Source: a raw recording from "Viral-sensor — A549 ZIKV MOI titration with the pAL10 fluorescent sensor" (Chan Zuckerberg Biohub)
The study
Live human lung adenocarcinoma A549 cells carrying a fluorescent Zika-virus sensor were filmed on a Dragonfly confocal. The collection is a dose series, with 16 fields per condition: uninfected (well 03) and Zika virus at MOI 5 (well 04), 1 (well 05) and 0.2 (well 06). Fields of one well may overlap, so they are not independent replicates.

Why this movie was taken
It is one routine field of the lowest dose, not chosen for what it shows. Left: pAL10 fluorescence (white), an archive projection that may not span the whole cell depth, reduced in size, gamma 0.7, fixed contrast; the brightest parts can saturate. Right: label-free phase of the same field, one plane. From general knowledge, not the record, such sensors are anchored in the endoplasmic reticulum and move into the nucleus once the viral protease cuts them. 100 frames, 30 min apart, 0 to 49.5 h after the first frame; time since infection is not recorded. 0.412 µm per pixel. Bleaching, drift and focus are uncorrected. No label marks which cells are infected.

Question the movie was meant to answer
At MOI 0.2, does the sensor's brightness or location within cells change over time, in which cells and when, and how do the cells' number and shape behave?

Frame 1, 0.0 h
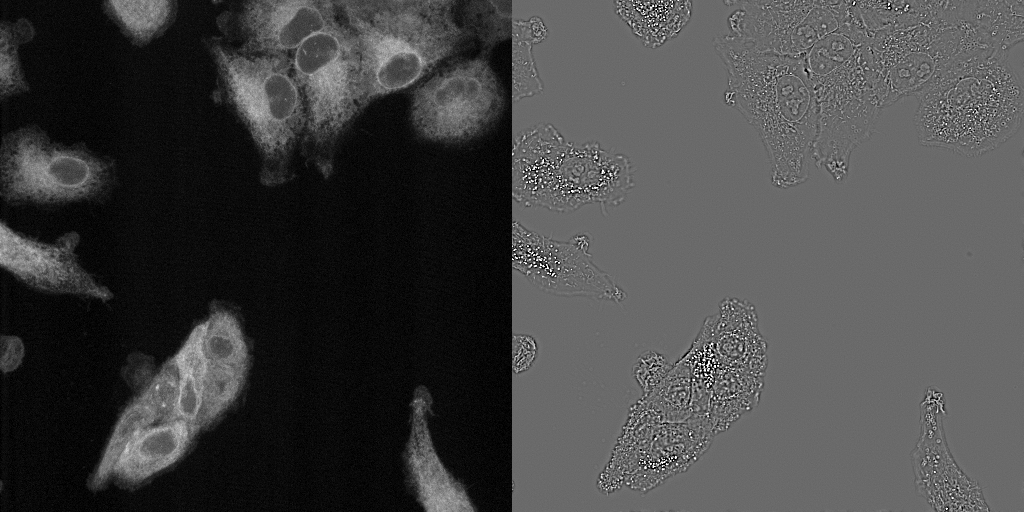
These A549 cells, a lung epithelial cancer line, carry pAL10 in what looks like the endoplasmic reticulum (ER): the sensor forms a mesh through the cytoplasm and a sharp rim around most nuclei, as expected because the nuclear envelope is continuous with the ER. Zika virus translates its polyprotein at ER membranes, where its NS2B-NS3 protease cuts it into working proteins. Sensors of this type generally exploit that protease, which frees a reporter to enter the nucleus, so the readout is a shift from ER to nucleus rather than brightness alone. At MOI 0.2, about 18% of cells would receive virus in the first round if entry were random, leaving most to be infected, if at all, by progeny from neighbours.

At this point no cell shows clear nuclear accumulation. Nuclei are darker than the surrounding ER, and their faint signal could be sensor above and below them in the projection or a little uncleaved leakage. This fits uninfected cells or infection too early to yield much protease; the two cannot be separated here. The dozen or so cells look healthy: they are spread and sparse, in small contacting groups or alone, some with drawn-out tails suggesting migration, and phase shows intact nucleoli and refractile granules, probably lipid droplets or vesicles. The open substrate leaves room to move and divide.

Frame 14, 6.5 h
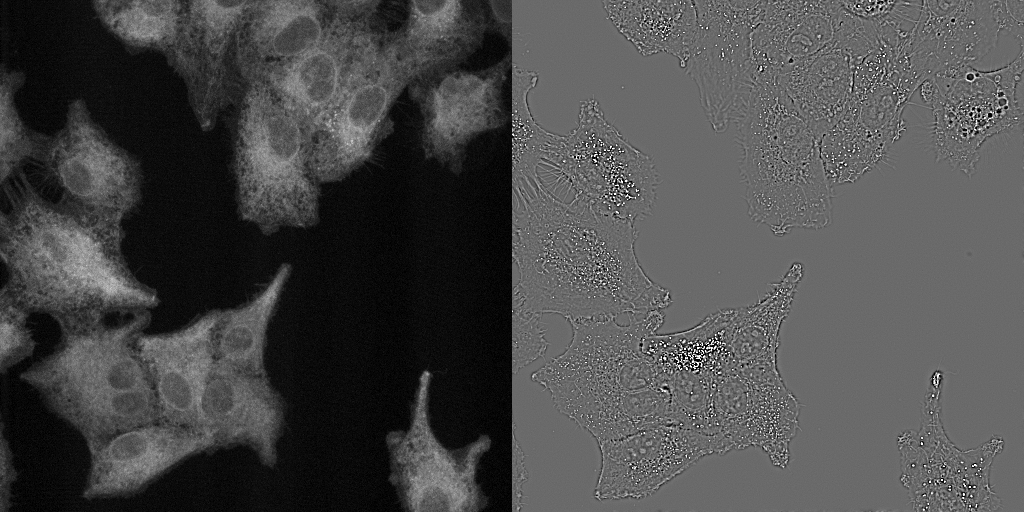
The A549 cells are spreading and migrating into open substrate, with no sign yet that viral protease is releasing pAL10. The sensor is still reticular, and nuclei are no brighter than the cytoplasm around them. Signal dims in many cells, most plainly in the lower group as it flattens from a compact, elongated cluster into a broad sheet. A thinner layer of ER would do this, though bleaching or focus may contribute.

Within the first hours the lower group pushes out lamellae and then pointed corners. Cells to its left advance and touch it by about 5.5 h, while the upper group extends downward. Extra cells enter from the field edges; I see no division. One spread cell in the lower group appears to have two nuclei.

An upper-right cell gains large, clear vacuoles from about 2 to 3 h, and they persist. Zika can cause ER-derived vacuolation in other cells, but without a nuclear shift, macropinocytosis or stress is equally plausible.

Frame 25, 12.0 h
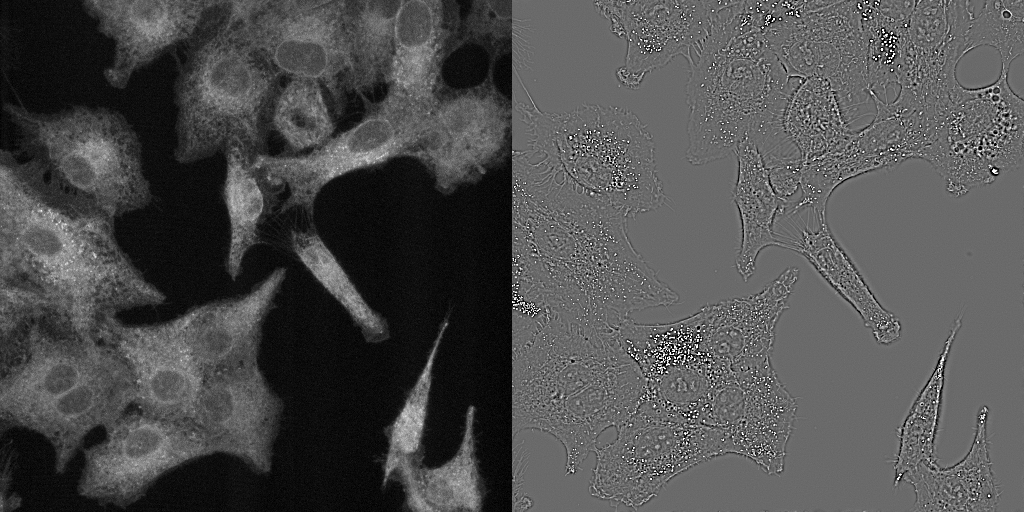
Two cells divide between 9.0 and 10.0 h: the tip cell of the upper group and the isolated cell at lower right. Each is replaced by a small, rounded pair trailing retraction fibres, thin adhesive strands left as a mitotic cell pulls in. By 11.0 h the daughters are re-spreading, and by 12.0 h several are spindle-shaped and moving apart. A rounded cell in the upper group now has irregular dark patches and no clear nuclear rim, so it may be entering mitosis too. Dividing does not show that these cells are uninfected.

Daughters look bright while compact and thick, which supports cell thickness as a cause of the earlier dimming. One has a bright nuclear region, but stacked ER could explain it; other visible nuclei remain darker than perinuclear ER, so no convincing protease readout has appeared.

The large left cell accumulates sensor puncta around its dark nucleus, from few at 7.5 h to many by 12.0 h. These could be ER clusters or sensor in lysosomes, and are not specific to infection. The vacuolated cell persists, again without a nuclear shift.

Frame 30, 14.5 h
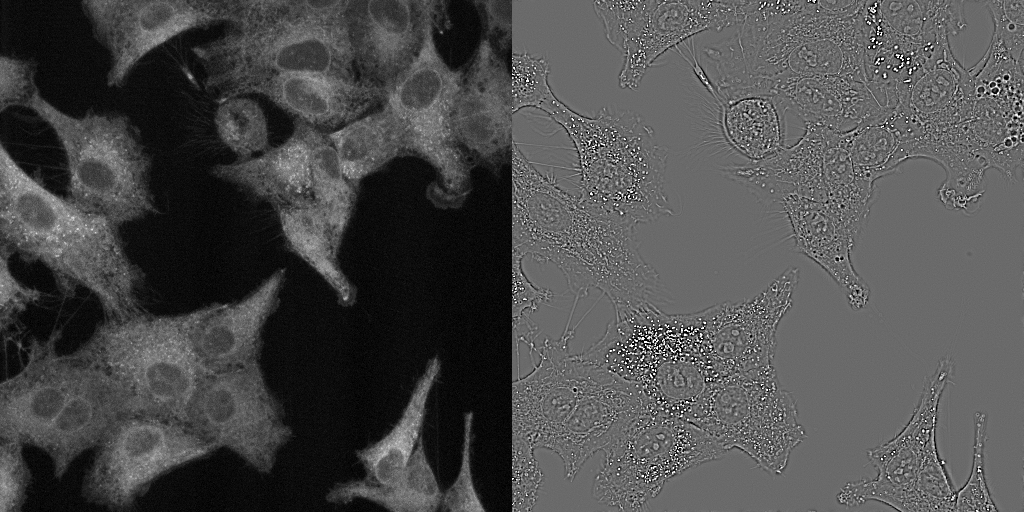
The upper group keeps proliferating, with no sign of protease-driven sensor release. The rounded cell suspected of entering mitosis at 12.0 h has divided by 12.5 h into two small, round daughters, which flatten over the next hour or two and regain clear nuclear rims. Its neighbour on the group's left edge then loses its even, dark nucleus by 14.0 h and is rounded up on retraction fibres by 14.5 h. Dark patches inside it are probably condensed chromosomes excluding ER, so it is likely in mitosis.

Daughters of the earlier tip-cell division separate: one crosses open substrate within about an hour, trailing long fibres, and joins the lower-right cells; the other appears to rejoin the upper group and extends downward. The daughter with the bright nuclear region shows no nuclear accumulation once spread, which favours stacked ER over cleavage.

Puncta persist in the large left cell and are conspicuous in the upper group. The vacuolated cell also persists, without a nuclear shift.

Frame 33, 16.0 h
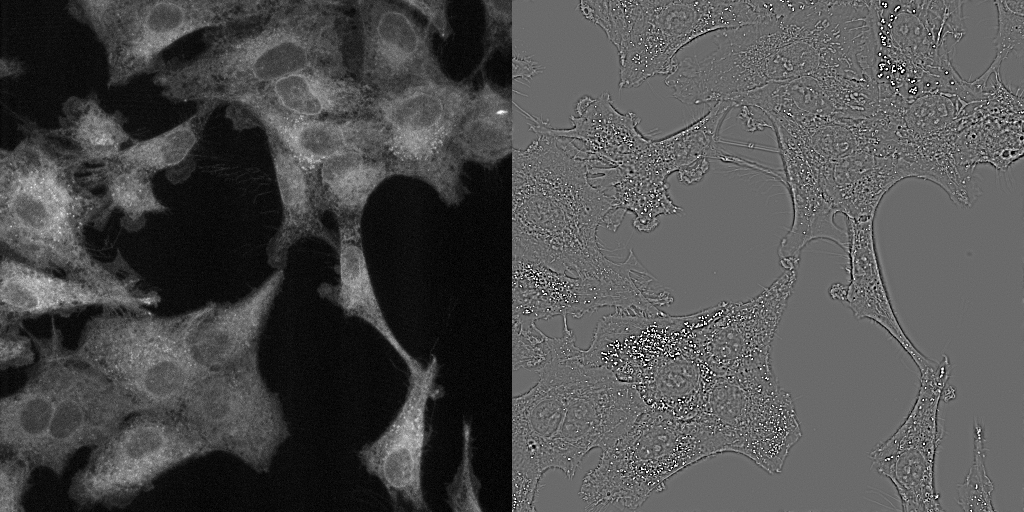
The A549 cells are still dividing and remodelling their contacts, with no visible protease-driven sensor shift. The rounded cell on the upper group's left edge was indeed in mitosis: it has split by 15.0 h, and one daughter moves left and re-spreads with a dark nucleus. The left-hand cell beside the large punctate cell divides quickly. It has an intact interphase-looking nucleus at 14.5 h, is rounded with bright ER clumps around dark, probably chromosomal patches at 15.0 h, and is two small daughters at 15.5 h. By 16.0 h these are pushing out ruffled lamellae, still too compact for a reliable nuclear readout.

The upper group's lower cell narrows into a bridge, touching a lower-right cell by 16.0 h. Such contacts could shorten the path for virus, but no transfer is visible.

Puncta persist in the large left cell around a dark nucleus, so they still do not track with cleavage. The upper-right cell's vacuoles, clear at 15.5 h, are hard to recognise at 16.0 h; collapse, movement or focus could explain that.

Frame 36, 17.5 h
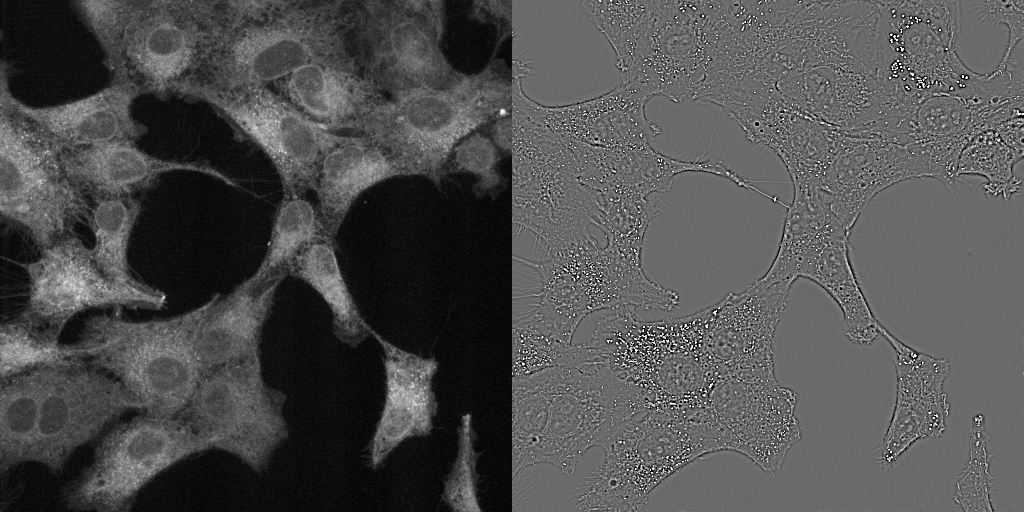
The A549 cells knit their groups together and keep dividing, still without protease-driven sensor release. The two left-hand daughters have re-spread and regained clear nuclear rims around darker nuclei, so their earlier compactness was not hiding a nuclear shift. Between them now sits the daughter that had moved left from the upper group. It turns back, stretching a thin process toward that group, ending in fine fibres that reach its edge by 17.5 h.

The upper and lower groups join by 17.0 h, with a cell body occupying the bridge at 17.5 h. Meanwhile the cell linking to the lower-right cell shortens, leaving only a thin tether between them. Contacts are therefore made and lost within an hour or so, probably through protrusion, adhesion and actomyosin contraction.

A cell at the right edge rounds up at 16.5 h, is two round cells at 17.0 h and is ruffling by 17.5 h, consistent with another division. It occupies the place of the vacuolated cell and is probably that cell, in which case large vacuoles neither prevented mitosis nor came with cleavage. The bright left cell contracts onto retraction fibres; its nucleus becomes hard to distinguish, but thicker overlying ER explains this as well as cleavage would.

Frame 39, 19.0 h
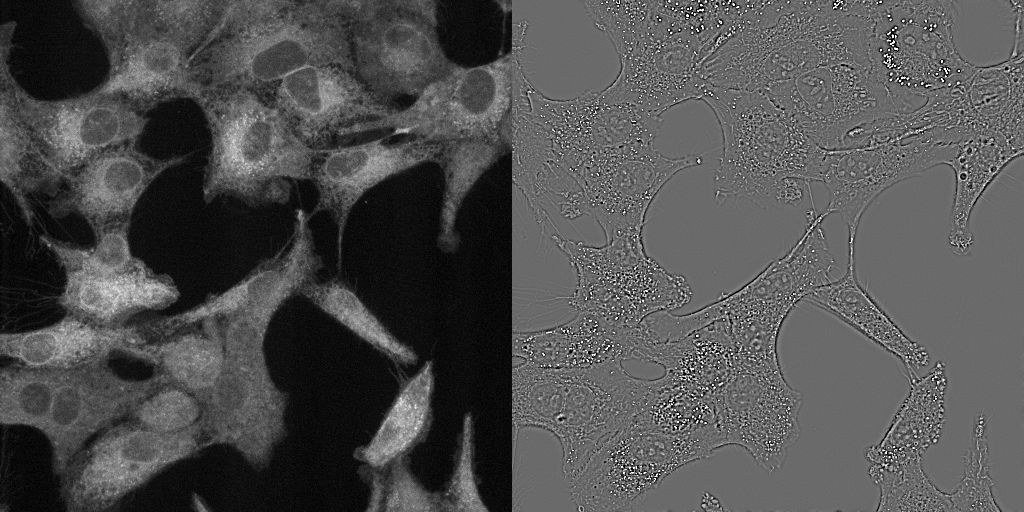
The A549 cells break the bridge they built at 17 h and divide again, still with no visible protease-driven sensor release. The granule-rich cell in the lower group rounds up on retraction fibres by 18.0 h, its ER surrounding a dark central patch, probably condensed chromosomes. It is two compact daughters at 18.5 h, which are re-spreading by 19.0 h. Both contain refractile granules, so these cytoplasmic bodies were probably partitioned between them. The daughters lack distinct nuclear rims and are too compact for a readout.

The bridge cell peels off the upper group and is drawn toward the lower one, leaving thin strands. The upper group's edge pulls back and ruffles, suggesting contractile tension overcame adhesion. The process reaching from the left also shortens, while the linking cell elongates and meets the lower-right cell again.

The bright left cell's nuclear rim is visible again, with no clear nuclear excess, so overlying ER remains the better explanation. A right-edge cell, probably one of the new daughters, stretches into open substrate.

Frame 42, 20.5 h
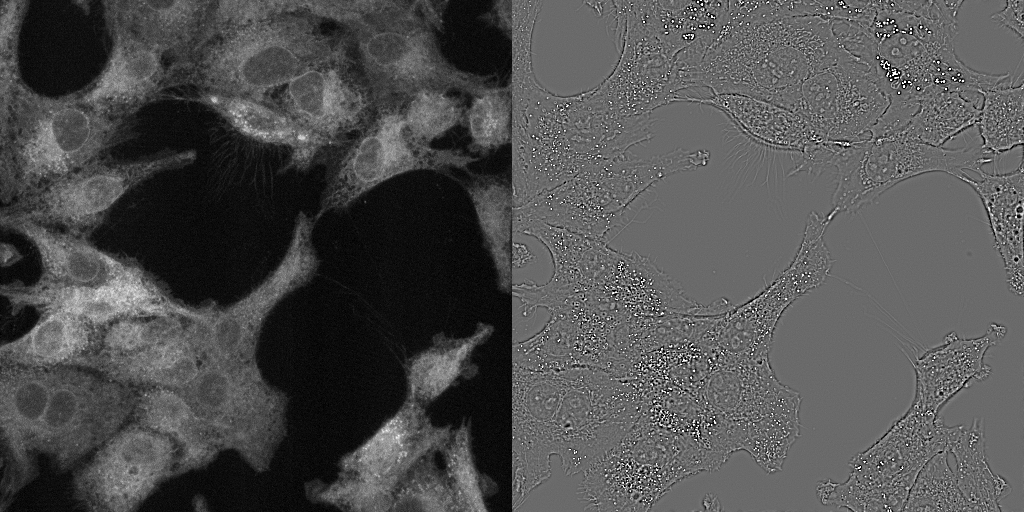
The A549 cells continue to divide and pull their connections apart, with no visible protease-driven sensor release. A cell at the upper right has a normal dark nucleus at 19.5 h, is compact with bright ER around dark, probably chromosomal patches at 20.0 h, and is two small cells by 20.5 h. The punctate cell on the upper group's lower edge may follow: its nuclear outline turns irregular at 20.0 h, then the body contracts into a spindle, leaving a fan of retraction fibres on the vacated substrate. It has not split, so mitosis remains a guess.

The linking cell crawls toward the lower-right cells behind a ruffling front. Its tail stretches into a thread by 20.0 h and has given way by 20.5 h, leaving fine strands, probably as traction exceeded rear adhesion. The bridge cell's tip meanwhile touches the upper group again.

The bright left cell spreads onto the lower group, and its nucleus reappears darker than the surrounding ER, strengthening the overlying-ER explanation. At least one lower-group daughter also seems to regain a darker nucleus.

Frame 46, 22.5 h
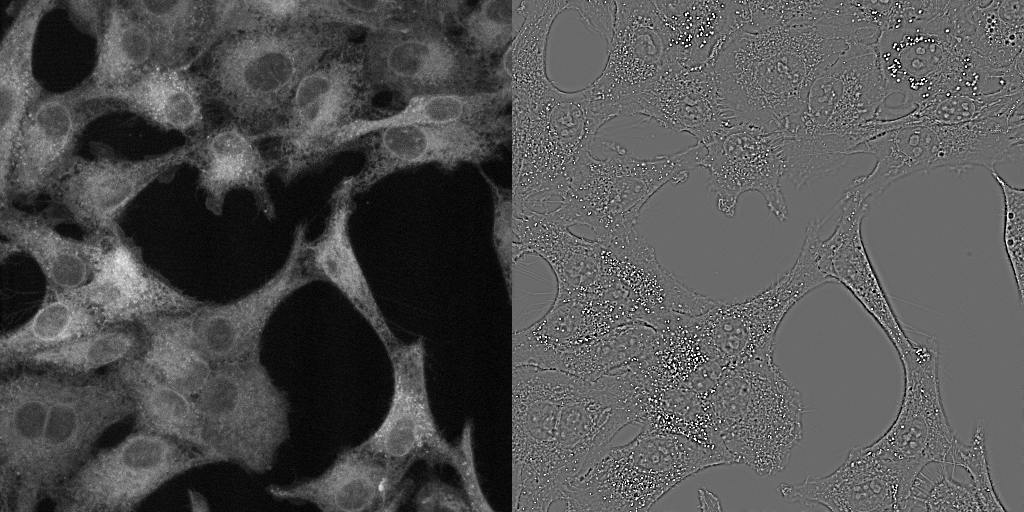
The A549 cells complete another division and rebuild the link between their groups, still with no clear protease-driven sensor release. The punctate spindle on the upper group's lower edge was in mitosis after all: it is two compact cells by 21.0 h, with nuclear rims visible by 21.5 h. Both carry sensor puncta, so these bodies were probably shared between daughters. One daughter moves left and re-spreads with a nucleus darker than its ER; the other pushes two protrusions into open substrate and is still too compact for a firm readout.

The linking cell reverses its migration. It points away at 20.5 h, extends a new front toward the bridge cell by 21.5 h, touches its tip at 22.0 h and reaches the upper group by 22.5 h, pulling out a long rear still joined to the lower-right cell. Its front and rear were probably reset by a shift in Rac and Rho activity. The left cell's process also reaches the upper group, enclosing a gap. Repeated crossings like these mix neighbours, but show no viral transfer.

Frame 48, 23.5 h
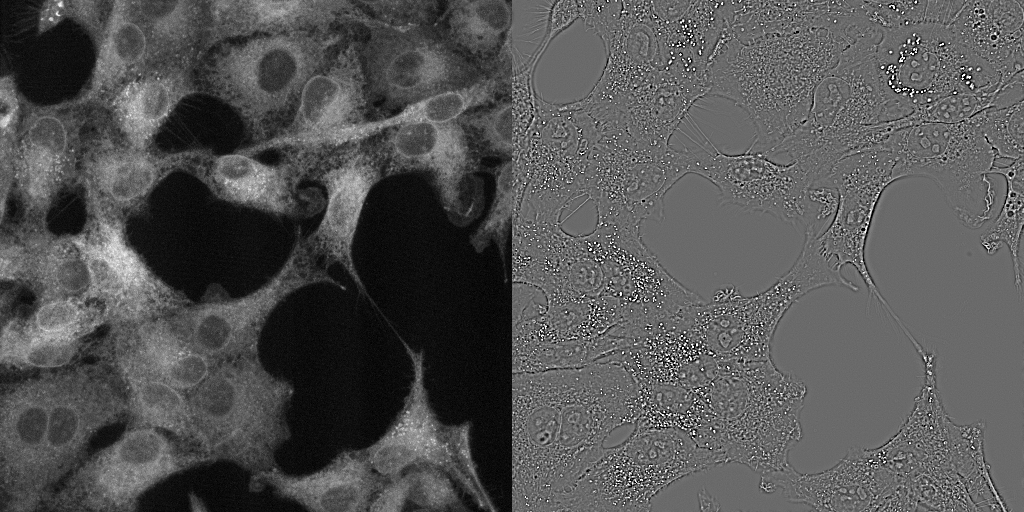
The A549 cells trade old connections for new ones, with no clear protease-driven sensor shift. A cell in the lower-right group has drawn in onto a fan of retraction fibres at 22.5 h, appears as one small round body at 23.0 h and is re-spreading by 23.5 h. It has probably divided, though the field edge cuts the scene and I see only one product.

The linking cell commits to the upper group: its body shifts forward and broadens there by 23.5 h, while its rear thins into a thread that still holds the lower-right cell. Front adhesion is probably winning over rear adhesion. It also pulls partly away from the bridge cell's tip, opening a small gap.

The compact punctate daughter narrows its two protrusions to one by 23.0 h, then shortens and turns a curled ruffle against the linking cell. Its nuclear rim is now distinct around a darker nucleus, settling the readout left open at 22.5 h.

Near the upper left, a gap that had almost closed at 23.0 h reopens across retraction fibres, so closure was only transient. On the right, a cell spreads a ruffling lamella to meet the right-edge cell. New contacts therefore keep exposing cells to different neighbours, without evidence of viral spread.

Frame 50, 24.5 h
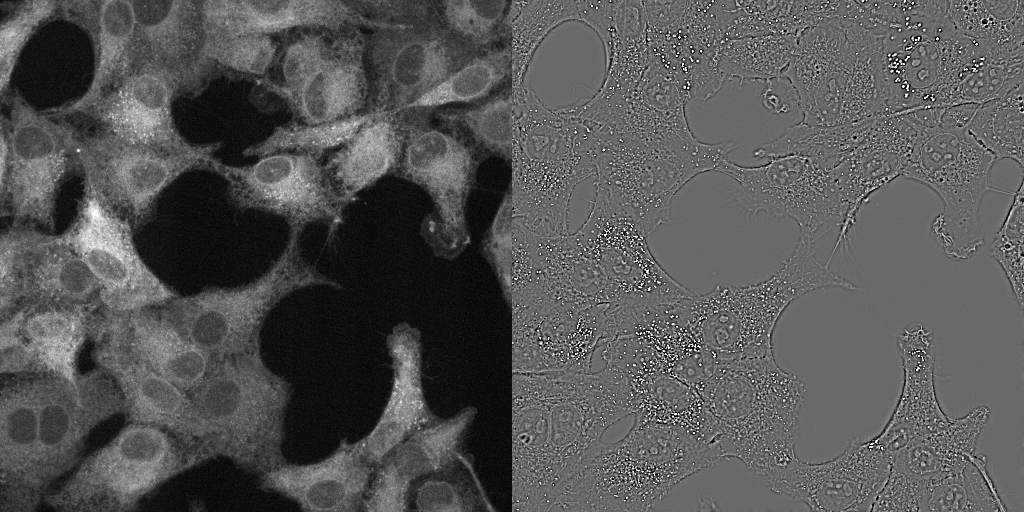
The linking cell finishes its move into the upper group, still without clear protease-driven sensor release. Its rear thread has failed by 24.0 h, leaving only a faint strand, and by 24.5 h its tail has been drawn in over a tuft of retraction fibres. Actomyosin contraction probably overcame the remaining rear adhesion. The lower-right cell, released from the tether, turns its pointed tip into a blunt, ruffling front. The linking cell's nucleus is now hard to distinguish, but the cell is compact, so thick ER could mask it.

The punctate daughter now touches the bridge cell's tip and keeps a nucleus darker than its ER. A neighbour on its right pushes a ruffling lamella into open substrate.

A broad cell above the upper gap contracts abruptly by 24.0 h, its nucleus becoming irregular, and exposes substrate. Smaller bodies occupy its place at 24.5 h, with a ruffle re-entering the gap. Mitosis is possible, but I cannot trace two daughters with confidence.

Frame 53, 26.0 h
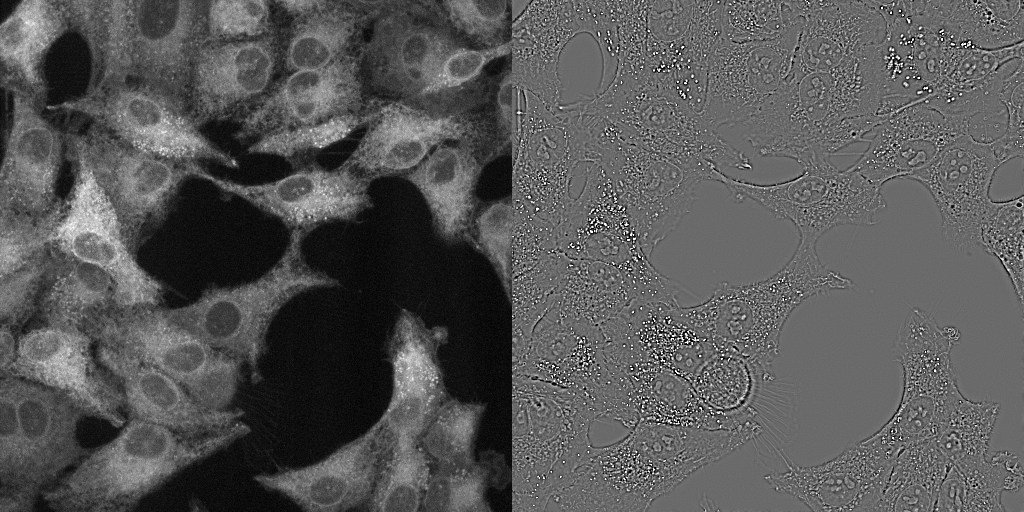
The A549 cells close most of the upper gap while another cell apparently enters mitosis, still with no clear protease-driven sensor release. The broad cell on the lower group's right edge loses its distinct nucleus and retracts by 25.5 h, then rounds up in phase over a fan of retraction fibres by 26.0 h. Its sensor signal stays dim there, perhaps because the raised body lies outside the imaged depth; it has not yet split.

Above, spreading cells narrow the gap to slits. The punctate cell to its left stretches into a spindle across it, its nucleus remaining darker than its ER. One smaller body above the gap regains a rimmed nucleus, compatible with recent division but not proof.

The linking cell re-spreads and its dark nucleus returns, supporting thick ER as the mask. Its right-hand neighbour draws in the ruffling lamella by 25.5 h, so that protrusion was exploratory and failed to hold.

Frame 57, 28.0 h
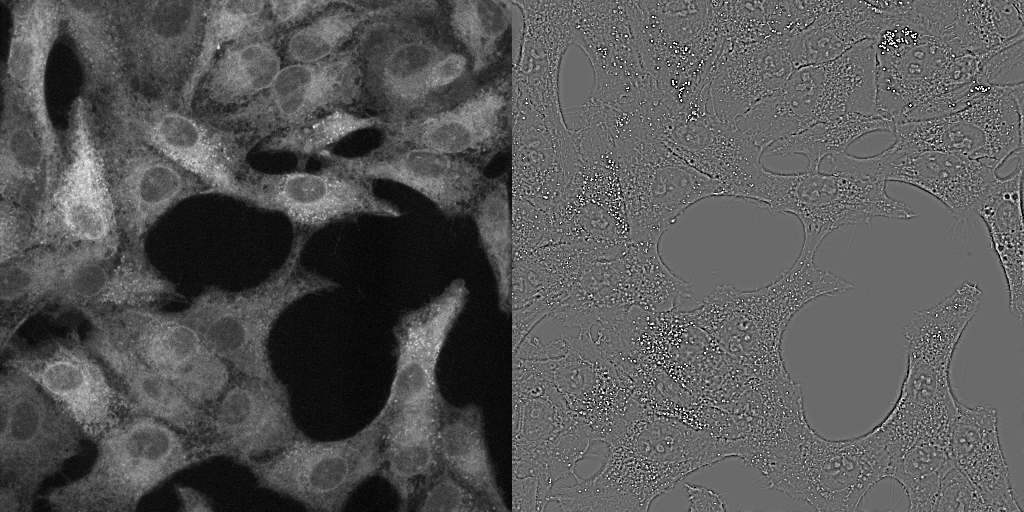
The cell that rounded up at 26.0 h was in mitosis: by 26.5 h two compact daughters have replaced it. By 27.0 h one is wedged among the granule-rich cells and the other re-spreads at the group's free edge. That spreading, with a lower neighbour's advance, joins the lower group to the lower-right cells by about 27.0 h and encloses open substrate. Both daughters stay dim and overlap neighbours, so their weak nuclear contrast is not evidence of cleavage.

The bright left cell abruptly withdraws its lower tail between 26.5 and 27.0 h, leaving fibres and piling up around a rear nucleus. Nuclear contrast fades as it thickens, then a clearer rim returns by 28.0 h, again favouring overlying ER.

The linking cell settles into the upper group beside its right-hand neighbour, its nucleus plainly darker than its ER. That neighbour draws in its downward extension and turns sideways, while the punctate daughter held at the bridge cell's tip pushes a pointed process toward the open substrate on its right. The upper slits widen again into two holes separated by a cell strand, so closure was incomplete. No convincing protease-driven nuclear shift appears.

